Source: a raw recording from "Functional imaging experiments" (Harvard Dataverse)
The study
Two-photon imaging of one mushroom body output neuron type (MBON03, MBON04 or MBON22) in each of 27 tethered Drosophila, in five 5-min trials: alone, before, during, and 1 h and 2 h after a second fly enters the arena. Some flies, inferred from file labels, were single-housed, group-housed or never given a second fly.

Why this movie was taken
It is the first, control trial of one adult female (single-housed, inferred from "iso"), head-fixed on an air-supported ball, alone, 10 min after mounting. MBON04 neurites express GCaMP6s and tdTomato. Three panels show one field: top, green, GCaMP6s (calcium); middle, GCaMP6s dF/F, black (0 or less) through purple and orange to pale yellow (4 or more), F0 being each pixel's 20th percentile, with dim pixels damped; bottom, magenta, tdTomato, a calcium-insensitive structural marker. Single plane, 0.311 µm/pixel, orientation unknown. 300 frames, 1.00 s apart, 0 to 300.6 s, each the mean of 8 raw frames; faster events are blurred. No timed stimulus; walking is not shown. Frames are rigidly aligned on tdTomato and smoothed; exposed edges are filled by reflection. Focal drift, deformation and bleaching are uncorrected, so changes shared with tdTomato may not be calcium. The authors excluded the first minute because laser onset appeared to affect fluorescence.

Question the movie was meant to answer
What is the calcium activity of MBON04 neurites while the fly is alone, and does it vary over time or between neurites, apart from changes shared with tdTomato?

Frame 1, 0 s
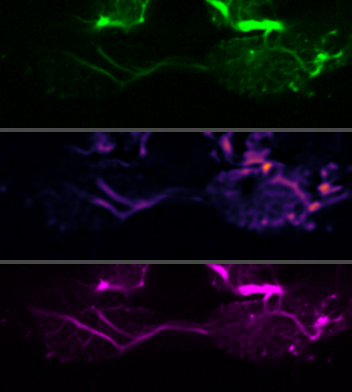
MBON04 is a mushroom body output neuron. In other work it is glutamatergic, with one cell per hemisphere, sparse dendrites in the β'2mp compartment of the horizontal lobe and dense axons on both sides of the brain (PMC4273437); the connectome adds substantial γ Kenyon cell input (PMC7909955). Training changes the odour drive of its neighbour MBON-β'2mp (PMC4416108), so MBON04 may likewise carry a learned or state-dependent value signal. With no timed stimulus, this trial probes its spontaneous activity in a lone fly, before any social encounter.

tdTomato outlines a neurite crossing the midline between two fine, lobed arbors, with thick processes and large varicosities around them. The arbors could be β'2 dendrites or the dense bilateral axons; the image alone does not decide. One arbor has much more GCaMP6s per tdTomato than the other, but that difference could be expression, depth or resting calcium, and the dF/F panel damps dim pixels, so the dimmer arbor's darkness does not mean it is inactive.

dF/F is already above its reference in the brighter arbor, its curved branch and the main branches of the opposite arbor. This may be ongoing calcium, although laser onset could contribute. In the thick processes and varicosities, tdTomato is also well in focus, so their dF/F (about 1 to 2.5) is not by itself evidence of calcium.

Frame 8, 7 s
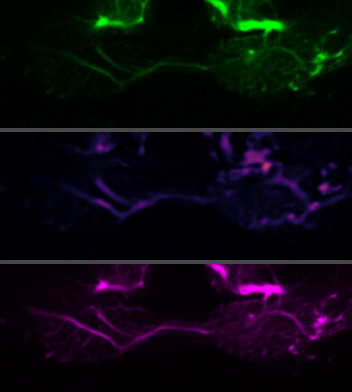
MBON04 goes through a brief calcium rise on both sides of the midline, then loses much of it. GCaMP6s relative to tdTomato climbs by about 12% in the brighter arbor and 20% in the opposite arbor within two seconds, then falls by about a fifth in both by 7 s. The curved branch changes most, and the crossing neurite rises and falls modestly with them. Because the two sides move together in a second or two, they probably share one drive, or belong to cells whose branches reach both sides. The rise and fall suggest a depolarization ending, with calcium then being cleared and GCaMP6s unbinding slowly.

The dimmer arbor's change looks small only because its GCaMP6s is faint; in proportion it is at least as large. Part of the curved branch's steep dF/F drop is focus, since its tdTomato also falls by about a fifth between 2 and 4 s, but the remaining loss is real.

The fly's four later trials also open with a bilateral rise that fades over several seconds, so a response to the onset of laser scanning is a likely trigger. The thick processes show no such transient relative to tdTomato.

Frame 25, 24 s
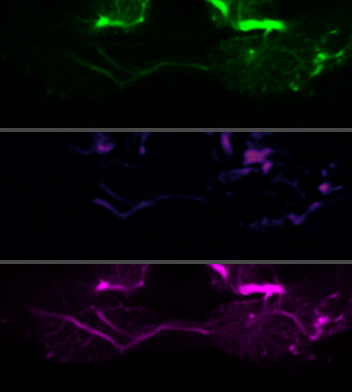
MBON04 holds or briefly regains its calcium, then becomes quiet on both sides. Between 7 and 13 s, calcium climbs again by about 10% in the brighter arbor, most clearly in the curved branch, and slightly in the crossing neurite. The opposite arbor shows little fresh rise; it keeps its elevated level until about 15 s. Both then fall: the brighter arbor mostly between 14 and 19 s, the opposite arbor a second or two later, losing about 30% by 24 s. So the two sides follow the same course, with the opposite arbor smoothing or trailing it. One depolarization probably reaches connected neurites on both sides, and the fall over several seconds suggests firing that tapers off, together with slow calcium clearance.

tdTomato declines only slightly, so neither focus nor bleaching explains the loss. The renewed rise means the opening is not just one smooth decay, but it does not rule out a lingering effect of laser onset, within the minute the authors excluded.

The thick processes keep a constant ratio of GCaMP6s to tdTomato throughout. Their steady dF/F therefore reflects how well they are in focus compared with their reference rather than sustained calcium.

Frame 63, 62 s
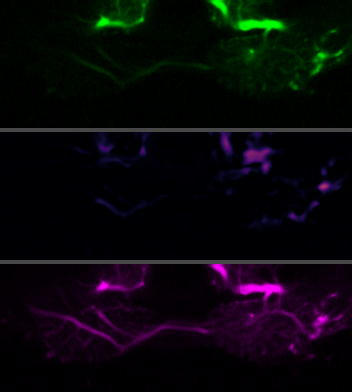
MBON04 stays quiet on both sides, with no third transient like the two at the start. The last of the opening calcium drains from the crossing neurite and the opposite arbor by about 30 s; after that GCaMP6s relative to tdTomato varies by only a few percent in both arbors. Both sides therefore reach a shared resting level, and neither shows independent activity. The low dF/F still visible in the opposite arbor's branches changes little relative to tdTomato, so it need not mean tonic drive. Slight dimming in both channels fits gradual bleaching or a small focal drift.

The thick processes and lateral varicosities keep a moderate dF/F, but here too GCaMP6s and tdTomato keep a nearly constant ratio. Their apparent elevation is best read as a baseline offset, and their flicker as small movements of the tissue.

The quiet follows the opening transients by tens of seconds, long enough for GCaMP6s to settle, so MBON04's input is probably weak or absent. Most of this interval still lies within the minute the authors excluded, so it may follow settling after laser onset and does not yet establish the lone fly's usual activity.

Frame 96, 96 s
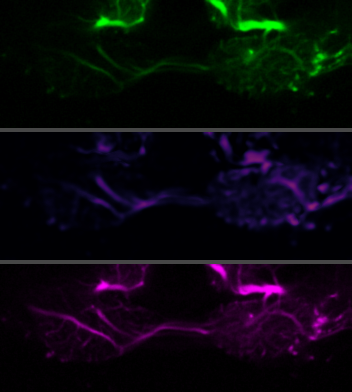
MBON04 begins a strong calcium rise on both sides after more than a minute near its resting level, broken only by a few-percent ripple around 65 s. Calcium edges up at 92-94 s, then jumps in a single second: by 96 s, GCaMP6s relative to tdTomato stands about 40% above the quiet level in the brighter arbor and 60% above it in the opposite arbor. The crossing neurite and the lateral neurite rise with them, and the curved branch roughly doubles. Such an abrupt, simultaneous change fits renewed depolarization, probably from Kenyon cell input or a change in the fly's internal state, reaching both arbors through shared input or through neurites that cross the midline. The order of spread is not resolved at one frame per second.

The opposite arbor looks weaker in dF/F because it is dim, but its proportional rise is the larger one. tdTomato is almost unchanged in both arbors across the jump, so movement cannot account for it. Coming well after laser onset, this is good evidence of spontaneous activity.

The thick processes stay flat relative to tdTomato, so they do not share the event to any visible degree, while the varicosities join it moderately.

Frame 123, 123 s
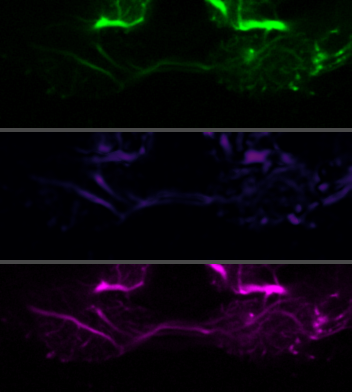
MBON04 peaks at 97 s, lets calcium decay by 106 s, then produces smaller rises at 109 s and from about 113 to 119 s without returning to its earlier quiet. In the brighter arbor, GCaMP6s relative to tdTomato peaks almost 50% above the quiet level, falls to about 25%, rebounds to about 35% and is near 20% at 123 s. The opposite arbor follows the same sequence at larger proportional size: about 80%, 35%, 66%, then roughly 50%. The crossing neurite does the same. MBON04 therefore works as a bilateral unit here, probably firing in clustered bouts as Kenyon cell drive or internal state fluctuates, over a calcium level that remains raised.

A few percent of that lasting elevation is probably not calcium, because the thick processes, which barely follow the bouts, drift upward in the same ratio as tdTomato bleaches faster than GCaMP6s. Most of the opposite arbor's elevation exceeds this drift.

By 123 s a diagonal neurite in the brighter arbor has become clearer in both markers while the curved branch weakens in both, so the plane is drifting slowly. This exaggerates the curved branch's apparent silence in dF/F.

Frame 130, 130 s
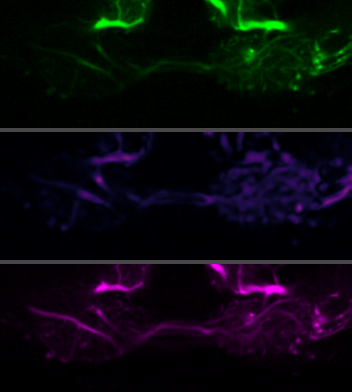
MBON04 starts another calcium rise, again on both sides. From about 127 to 130 s, GCaMP6s relative to tdTomato climbs by roughly 15-20% in the brighter arbor and by a similar share in the opposite arbor, with the crossing neurite in step. The opposite arbor's tdTomato hardly changes meanwhile, so its rise is not a focus effect. A shared drive rising over about three seconds, perhaps from Kenyon cells across both lobes, is the simplest reading, and this may be the beginning of another bout.

Within the brighter arbor the fine twigs fill in visibly (dF/F about 0.5 to 1) and the curved branch seems to lag. That difference comes largely from the plane: between 124 and 127 s the brain moves, the curved branch loses about a quarter of its tdTomato, and an arched neurite comes into view. Corrected for tdTomato, the tissue along the curved branch still shows the largest rise, about 40% over its level at 123 s, at the same time as the twigs. So there is no sign that calcium begins in the twigs.

The thick processes flicker with the plane but keep their ratio to tdTomato.

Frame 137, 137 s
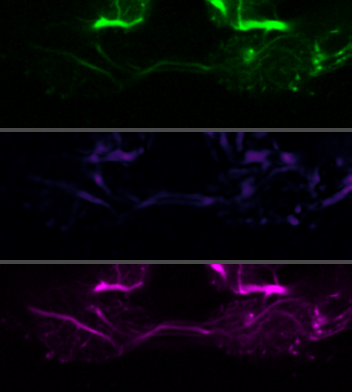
MBON04 completes this brief bout on both sides together. Calcium is at its highest from 130 to 132 s, then GCaMP6s relative to tdTomato falls by about a fifth in each arbor by 137 s, and the crossing neurite declines with them. Proportionally the opposite arbor loses as much as the brighter one, although its branches look only modestly dimmer in dF/F. So firing probably ended at the same moment on both sides, through shared drive or neurites linking them, and calcium clearance and slow GCaMP6s unbinding spread the fall over about four seconds.

In the brighter arbor, the twigs and the curved branch reach their maximum within about a second of each other and then fade at a similar pace. The branch stands out more clearly at 131-132 s, but its tdTomato also brightens slightly then, so small focal movements can explain that. These frames give no order of spread between twigs and larger neurites.

The tdTomato outline of both arbors stays nearly constant during the fall, apart from small shifts around 133 s. The thick processes change spot by spot with those shifts and keep their ratio to tdTomato, so they add nothing to the bout.

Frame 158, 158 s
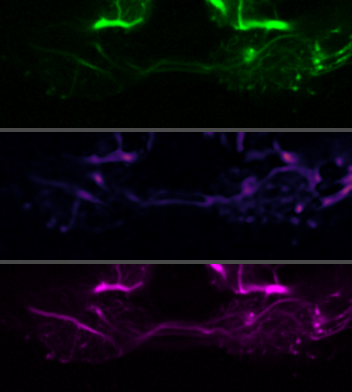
MBON04 settles to a low calcium level by about 142 s, then produces two abrupt bilateral rises about 13 s apart. GCaMP6s relative to tdTomato jumps at 144-145 s, by about 20% in the brighter arbor and 25% in the opposite one, decays until 154-156 s, and jumps again at 157-158 s, by about 25% and 35%. The crossing neurite rises both times. The shape, a fast rise and a fall over several seconds, fits short episodes of firing, and the second rise is not yet over.

Both onsets come with a change of plane. tdTomato loses the original curved branch, and the bright curved structure in the brighter arbor is now a different, arched neurite running from the crossing tract toward the lateral strands. Individual branch brightness is therefore unreliable. However, the opposite arbor's total tdTomato stays almost constant while its GCaMP6s rises, so its gains are mainly calcium, and in the brighter arbor the rise also exceeds the tdTomato change.

The thick process beside the brighter arbor gains dF/F at one end and loses it at the other with no change relative to tdTomato, as expected of tissue crossing focus. A body movement may accompany the drive to MBON04, but walking is not shown.

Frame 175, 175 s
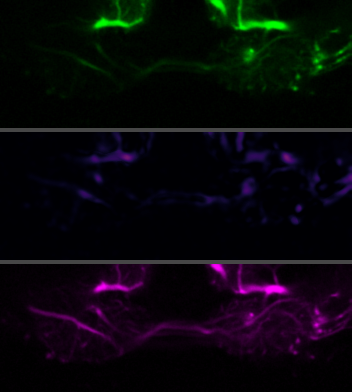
MBON04 sustains raised calcium in both arbors for about 11 s, longer than the preceding brief rises, then loses it within a few seconds. In the opposite arbor GCaMP6s relative to tdTomato peaks near 160 s, dips at 164-165 s and peaks again at 168 s, at almost twice the quiet level. The brighter arbor shows a flatter plateau at about 35% above quiet with its own maximum at 168 s. Both then fall together, by about 20% and 30%, and reach a trough around 173-175 s. Such a plateau suits continued or repeated firing, probably under Kenyon cell or state-dependent drive, followed by clearance when the drive falls.

The two sides share the maximum at 168 s and the collapse to within about a second, and the opposite arbor's tdTomato scarcely changes, so the synchrony is a calcium event and not an effect of movement. At 175 s the brighter arbor is back near its resting level, while the opposite arbor stays somewhat above it.

Small changes of plane continue: the two ends of the thick process change in opposite directions at 164 s and at the end, yet its ratio to tdTomato stays flat. The arched neurite's brightness is affected by these shifts.

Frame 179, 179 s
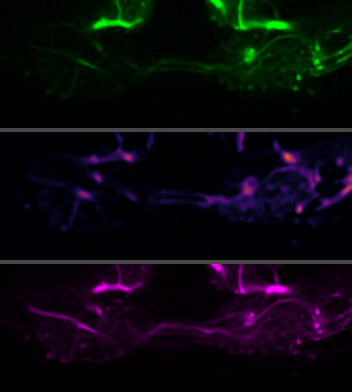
MBON04 begins another calcium rise in both arbors, only a few seconds after its last trough. GCaMP6s relative to tdTomato creeps up from about 176 s and accelerates at 178-179 s, for a total gain of a little over 20% on each side, with the crossing neurite and lateral neurite following. The matched size and timing point to one drive shared across the midline. A gradual start followed by a steeper climb would suit Kenyon cell input building until firing increases, but the peak is not yet visible.

The steepest step coincides with a change of plane: tdTomato redraws the crossing strands, sharpens the arched neurite of the brighter arbor and shows the fine twig in the opposite arbor, as at 158 s. This enlarges the arched neurite's apparent brightening and the thick process's gain at one end. It does not explain the opposite arbor's rise, because tdTomato summed across that arbor hardly changes, and in the brighter arbor GCaMP6s gains clearly more than tdTomato.

The recurring pairing of plane change and calcium rise may mean that MBON04 drive accompanies body movement. In other work, glutamatergic neurons across the fly brain become more active during walking (PMC10168698), but walking is not shown here.

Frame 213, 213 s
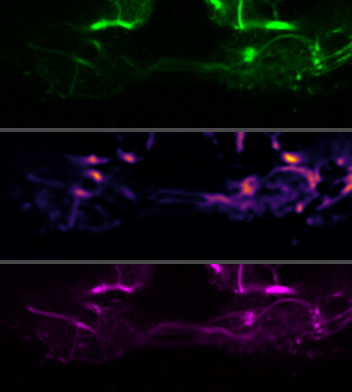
MBON04 enters its most active stretch so far, with four bilateral calcium peaks at about 181, 190, 201 and 213 s. The troughs between them, near 187, 193-196 and 206 s, lose only part of the signal, so calcium never returns to the quiet level. In the opposite arbor GCaMP6s relative to tdTomato reaches about 1.9, 1.8, 2.0 and 2.2 times quiet; in the brighter arbor about 1.5, 1.5, 1.45 and 1.6 times. Fine twigs, larger branches and the crossing neurite rise together. Peaks every ten seconds or so suit clustered bouts of firing, probably driven by fluctuating Kenyon cell input or internal state and shared across the midline.

The bright arch in the brighter arbor is the neurite that came into focus as the plane drifted, and it is not comparable with the branch seen in the first minutes. Small excursions of the plane continue and tend to accompany the peaks, but tdTomato in the opposite arbor varies far less than its GCaMP6s, so the bouts are real.

The thick processes also look brighter in dF/F at 202 and 213 s. Relative to tdTomato they change by only a few percent, so these are refocusing effects and the thick processes remain outside the bouts.

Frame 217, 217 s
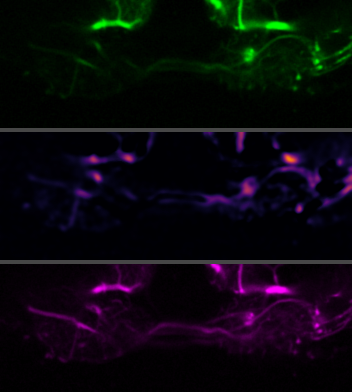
MBON04 drops out of its strong bilateral bout, and calcium falls in both arbors over about four seconds. GCaMP6s relative to tdTomato declines by about 15% in the brighter arbor and 20% in the opposite one, beginning in the same second after 213 s, with the crossing neurite declining alongside. This pace suits firing that falls sharply near 213 s, followed by calcium clearance and GCaMP6s unbinding. The match between sides again supports drive shared across the midline.

In the brighter arbor the twigs reach near-zero dF/F by 217 s while the larger branches stay visibly elevated. This mainly reflects the lower starting signal of the thin twigs: relative to tdTomato, twigs and larger branches lose their calcium at a similar pace, so no difference in clearance can be claimed. The fall is also incomplete, since the opposite arbor remains about 70% above the quiet level.

tdTomato stays nearly constant across the opposite arbor and falls only a little in the arched neurite, so the decline is chiefly calcium. The thick process beside the brighter arbor dims slightly with the plane and does not change relative to tdTomato, so it is not coupled to the bout.

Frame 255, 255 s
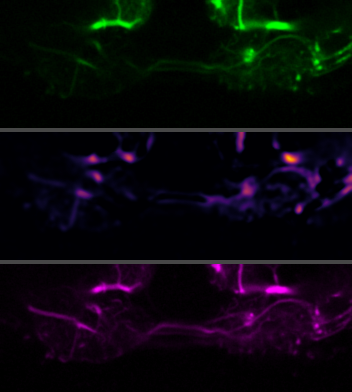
MBON04 decays to an intermediate level by 223-230 s, then produces two further bilateral calcium rises separated by a lull. GCaMP6s relative to tdTomato climbs at 231-235 s to about 1.5 times the quiet level in the brighter arbor and almost 1.9 times in the opposite one, falls through 238-248 s, then jumps at 249-251 s to about 1.5 and 2.0 times and holds most of that to 255 s. These bouts are only somewhat smaller than the one at 213 s. They suit continued fluctuation of Kenyon cell drive or internal state.

The two sides remain locked together: the second rise starts in both arbors at 249 s and peaks in both by 251 s, and the crossing neurite and lateral neurite join it. The opposite arbor only looks late in dF/F because it starts from a dimmer level. tdTomato in the opposite arbor stays nearly constant, so movement does not create the rises.

The plane does jitter around 248-251 s, when the thick processes dip and recover in tdTomato. Their GCaMP6s follows tdTomato, so brightening there is structural. The coincidence again leaves open that body movement accompanies MBON04 drive.

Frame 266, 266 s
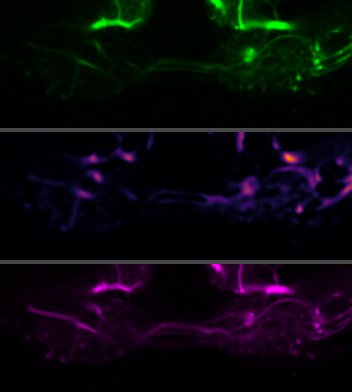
MBON04 produces one of its strongest bilateral calcium bouts. After a shallow dip at 259 s, GCaMP6s relative to tdTomato climbs for three seconds and peaks at about 262 s, at 1.6 times the quiet level in the brighter arbor and 2.3 times in the opposite one. This is at least as high as the bout at 213 s. Twigs, larger branches, crossing neurite and lateral neurite rise in the same frames, which fits a strong depolarization shared across the midline, probably from Kenyon cell drive or a change of state.

The bout then fades gradually. By 266 s the opposite arbor is back to about 1.9 times quiet and the brighter arbor to 1.5 times, so both sides still carry raised calcium even though dF/F in the thin twigs already looks low. The larger branches stay conspicuous because they are brighter to begin with; no order of loss between twigs and branches can be read from this.

tdTomato stays nearly constant in the opposite arbor until the last frames, so the bout is mainly calcium. The thick process brightens and dims out of step with the arbors and follows tdTomato, so its changes come from small movements of the plane.

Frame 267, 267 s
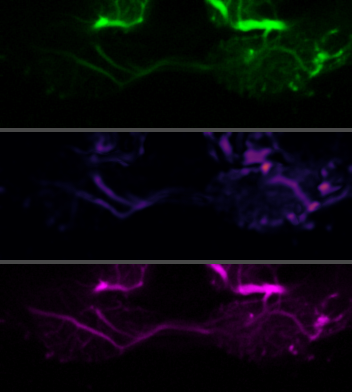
The brain moves relative to the focal plane within about a second, so new branches appear and old ones vanish, but MBON04 itself changes little. tdTomato changes as much as GCaMP6s does. In the opposite arbor the long and shorter branches now meet the crossing neurite in a clear V, the original curved branch of the brighter arbor replaces the arched neurite, and the doubled crossing strands fade. This is very nearly the view of the first two minutes, so a slow drift that took more than two minutes has been undone at once, perhaps by a body movement; an adjustment of focus cannot be excluded.

Because the plane now matches the early one, the calcium level can be compared directly. GCaMP6s relative to tdTomato is about 1.5 times the early quiet level in the brighter arbor and 1.85 times in the opposite arbor; differential bleaching explains only about a tenth of that. Neither ratio has changed much from 266 s. MBON04 is therefore still decaying from the bout at 262 s on both sides, and there is no new bout.

The low dF/F of the twigs is misleading here, and the apparent gain in the V-shaped branches is mainly refocusing.

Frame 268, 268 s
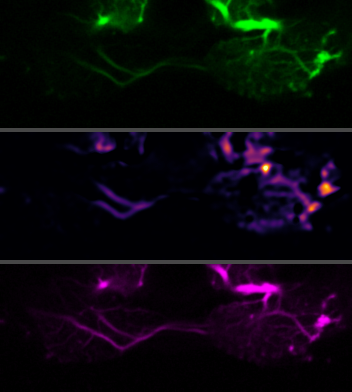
The brain keeps moving and passes beyond the plane of the first minutes, so MBON04's apparent calcium gain here is structural. The steepest gains, in the stalk beneath the thick process (dF/F from about 2 to nearly 4) and the lateral varicosity (about 2 to 3), come where tdTomato also draws these parts more strongly. Relative to tdTomato, the varicosity's GCaMP6s actually falls slightly. The thick process changes outline in both channels, and its counterpart across the midline shrinks to a knot.

In the brighter arbor, the junction with the lateral neurite rises to about 2.5 and twigs brighten in patches separated by dark gaps, while tdTomato redraws the fine branches. Earlier bouts filled the arbor more evenly, so this mosaic suits different twigs entering focus. Summed over the arbor, GCaMP6s relative to tdTomato is unchanged, which argues against a real rise.

The opposite arbor also keeps its ratio, still well above the early quiet level, although many of its twigs have left the plane and its V-shaped branches show a dF/F near 1 or below. So MBON04 probably still carries raised calcium on both sides from the bout at 262 s, with no new bout.

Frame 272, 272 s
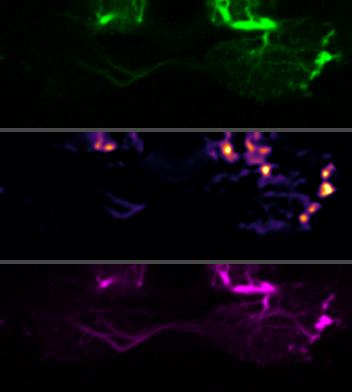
MBON04 loses calcium on both sides over about four seconds, completing the decay of the bout that peaked at 262 s. GCaMP6s relative to tdTomato falls by about 15% in the brighter arbor and 20% in the opposite arbor, and the crossing neurite declines with them. The curved branch's dF/F drops smoothly from above 1 to about 0.5-0.7 and the fine twigs fade too. tdTomato also thins while the brain settles into its new plane, but GCaMP6s loses more. That pattern suits firing having ended, followed by calcium clearance.

The opposite arbor's V-shaped branches fade from about 1 to 0.5. Part of that is focus, because tdTomato dims and shifts there, yet the loss relative to tdTomato matches the other side in timing and size. The fall is therefore probably shared, as in earlier bouts.

Meanwhile the lateral varicosity climbs to nearly 4 in dF/F, with gains in a bead below the lateral junction and in the thick process nearer the midline. tdTomato redraws all three, and the varicosity's ratio to tdTomato does not rise. These gains are refocusing, seen against a reference set while the structures lay outside the plane.

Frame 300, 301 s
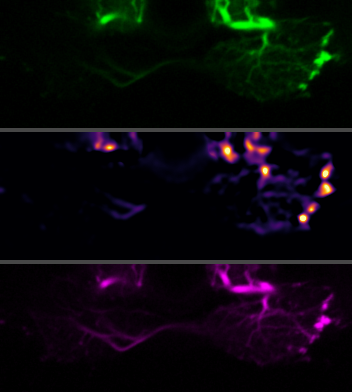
MBON04 reaches a trough around 273-278 s and then produces a further bilateral bout before the trial ends. From 279 s, GCaMP6s relative to tdTomato climbs in both arbors, by about 25-30% at its height near 283-288 s, and the crossing neurite follows. The opposite arbor falls back at 290 s and wavers to the end; the brighter arbor declines more gradually and stays raised. Because the plane is steady through this period, the rise is probably real calcium entry from renewed Kenyon cell or state-dependent drive. It looks faint in dF/F only because the reference was set mostly in other planes and few of the opposite arbor's twigs are in view.

The lateral varicosity and the stalk under the thick process hold near 4 in dF/F for almost 30 s. They jumped with the change of plane, and relative to tdTomato they are no higher than before it, which fits structures newly in focus being compared with a dimmer earlier reference. The lowest bead's further climb also comes with stronger tdTomato.

Across the trial, MBON04 thus shows recurrent spontaneous bouts that both arbors share in timing, with different apparent sizes on the two sides, while the thick processes take almost no part.

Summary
MBON04 is known from other work to take Kenyon cell input in β'2mp and to send dense axons to both sides of the brain (PMC4273437). Here, in a lone fly, its two arbors show recurrent calcium bouts that rise and fall together. An opening bilateral transient at 1-3 s, with a smaller shoulder or rebound to about 15 s, fades by 24 s, within the minute the authors excluded. MBON04 then rests until about 92 s. An abrupt bilateral rise peaks at 97 s, with smaller ones at 109 and 113-119 s, 130-132 s and 145 s. From 157 s bouts come closer together and larger: 158-169, 181, 190, 201, 213, 234 and 251 s, with the highest at 262 s, about 1.6 times the quiet level in the brighter arbor and 2.3 times in the dimmer one. A further bout follows at 279-289 s. Fluctuating Kenyon cell drive or internal state probably produces them. The focal plane drifts one way from about 108 to 266 s, so a different, arched neurite replaces the curved branch; at 267 s it snaps back to the opening plane and by 268 s passes beyond it. The bright varicosities of the last 30 s reflect that jump.

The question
The movie answers largely, for this fly. MBON04 calcium varies strongly over time: GCaMP6s relative to tdTomato ranges up to about twofold in arbors whose tdTomato is nearly constant before 267 s. The two arbors hardly differ in timing (correlation 0.96 from 60 to 266 s, and 0.9 after slow trends are removed), and the same holds in this fly's four later trials. The apparent one-sidedness in dF/F comes from the dimmer arbor's faint GCaMP6s, which the panel damps. Neurites do differ in size: the dimmer arbor changes proportionally more, varicosities less, and the thick processes by only a few percent, so their steady dF/F is a focus and baseline effect. All five trials of this fly open with a bilateral transient, which supports a laser-onset response and the exclusion of the first minute. A slow upward drift of about 10% in the ratio, seen in the thick processes too, is probably differential bleaching. dF/F of single branches is unreliable after about 124 s, and one fly without a locomotor record cannot define typical activity or its cause.

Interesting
1. Both arbors share every clear bout. Common drive to the two MBON04 cells, or each cell's own branches on both sides, could explain this. Confidence in the synchrony is high, in its cause low. Labelling or silencing one MBON04 cell while imaging both arbors would separate them.

2. Bouts from 124 to 265 s tend to accompany excursions of the plane (correlation about 0.5; steps near 126, 145, 158, 179 and 250 s), although the rise at 96 s has none. Movement-related drive may reach MBON04: glutamatergic neurons become more active during walking (PMC10168698). Confidence is low to moderate. Aligning tdTomato-corrected volumetric calcium to ball rotation, with a GFP control in place of GCaMP6s, would test it.

3. The thick processes barely change relative to tdTomato while the arbors' signal nearly doubles. They may be large neurites that admit little calcium, or belong to other labelled cells. Confidence is moderate, because their brightest pixels are clipped in the display, although the unclipped rim is also nearly flat. Tracing them to their cells and imaging voltage there and in the arbors would decide.

